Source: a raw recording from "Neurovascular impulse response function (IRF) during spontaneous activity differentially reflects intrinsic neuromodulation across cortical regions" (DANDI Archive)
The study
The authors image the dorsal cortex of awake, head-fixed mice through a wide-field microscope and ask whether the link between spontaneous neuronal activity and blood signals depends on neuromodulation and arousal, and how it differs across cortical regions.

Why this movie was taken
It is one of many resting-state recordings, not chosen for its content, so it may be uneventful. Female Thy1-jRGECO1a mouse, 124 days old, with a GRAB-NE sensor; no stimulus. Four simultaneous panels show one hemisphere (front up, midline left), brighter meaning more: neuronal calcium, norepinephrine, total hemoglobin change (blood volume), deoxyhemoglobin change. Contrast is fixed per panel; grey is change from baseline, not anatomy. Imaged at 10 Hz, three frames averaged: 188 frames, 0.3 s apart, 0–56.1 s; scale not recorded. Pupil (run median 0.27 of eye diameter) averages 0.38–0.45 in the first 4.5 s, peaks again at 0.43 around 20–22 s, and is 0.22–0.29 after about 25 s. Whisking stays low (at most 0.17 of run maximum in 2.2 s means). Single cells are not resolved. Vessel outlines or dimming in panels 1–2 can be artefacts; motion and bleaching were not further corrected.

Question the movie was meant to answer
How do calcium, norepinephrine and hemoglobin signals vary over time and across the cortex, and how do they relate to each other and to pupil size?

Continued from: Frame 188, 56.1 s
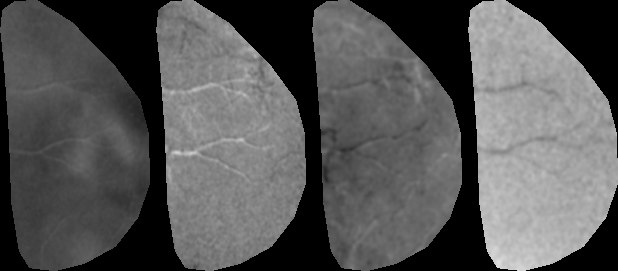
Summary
The dorsal cortex couples pyramidal firing, noradrenergic tone and blood supply. Its neurons fired in short, shifting bursts, mid-anterior (0, 3, 19.5, 32.4, 38.4 and, weakly, 46.5 s), medial, posterior or posterolateral, separated by silences deepest in recently active mid-anterior cortex. Several bursts were followed within about a second by filling of the lateral arteries, then engorged tissue and midline veins low in deoxyhemoglobin. When inflow collapsed, tissue deoxyhemoglobin rose first and the veins often exceeded it about 0.3 s or more later, consistent with delayed drainage. The two large, long surpluses (0-5 and 19-24 s) accompanied both periods of wide pupil. With a small pupil after 25 s, burst responses were smaller and briefer. Hemisphere-wide deoxygenation at 11.7, 13-14, 17 and 41-46 s, and blood-volume swings every two to three seconds at 48-56 s, exceeded what local firing explains, suggesting changes in arterial tone, blood pressure or breathing.

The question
The movie answers much of this for one run. Calcium varied regionally over about a second; hemoglobin combined regional responses with hemisphere-wide swings. Blood volume followed local calcium by about 0.9 s, very closely in mid-anterior and medial cortex (correlation about 0.9), less in posterior cortex (0.67), weakly in posterolateral (0.44) and anterolateral (0.37) cortex, and hardly at all frontally (at most 0.2). Another clip from this mouse shows a similar map, but one other mouse was coupled almost everywhere and another hardly anywhere. Coupling was tighter in the first half, with the wider pupil, than in the second (mid-anterior 0.96 against 0.75, frontal 0.64 against -0.07), although the smaller bursts of the second half also lower it. Single episodes agree: local filling at 38.4-39.6 s and in posterior cortex at 22.2-23.1 s, loose coupling at 17.1 and 48-56 s. Both calcium and arterial filling were greater when the pupil was wide.

GRAB-NE varied inversely with blood volume without delay, almost perfectly over arteries (-0.93), which points to hemoglobin absorption; in other work absorption can explain much of GRAB responses (PMC12119086). With the blood-proportional part removed, GRAB-NE follows the pupil: high at 0-5 s, low by 17-18 s, high again at 18-24 s, lowest near 45 s. Frontally that correlation is 0.91 (0.85 without the slow trend). This removal would also hide real noradrenergic constriction, so what norepinephrine does to the vessels remains unresolved.

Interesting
1. The posterolateral neurons fired repeatedly (9.6, 11.1, 31.5, 33.9, 43.5 s) without a distinct local blood patch. Over 25 such peaks, local volume rose only about 0.2 µM relative to surrounding tissue 0.9 s later, perhaps because coupling there is weak or their bursts too brief. Fairly sure of the mismatch, unsure of the cause. Test: burst-triggered blood averages across runs and regions, matched for calcium size and duration.

2. Frontal cortex combined the clearest pupil-linked norepinephrine signal with the weakest calcium-blood coupling. Norepinephrine may oppose dilation there, or frontal vessels may follow systemic signals. Low to moderate confidence: absorption was removed only by regression, and the pupil link held in another clip of this mouse, more weakly in a second mouse, and not in a third. Test: a norepinephrine-insensitive control sensor, and adrenergic blockade.

3. Widespread calcium recruitment coincided with sudden venous blood loss (18.3, 31.8, 38.4, 46.2, less distinctly 52.2 s). Paired vessel edges show motion, but were no larger than at other times, and the loss persists across the full width of the veins, so displacement alone is unlikely. In other mice, draining veins lose blood at locomotion onset before arteries fill, perhaps making room for them (PMC11931294). Sure of the coincidence, moderately sure that veins really empty. Test: body video or EMG, intracranial pressure, and two-photon measurement of venous diameter.

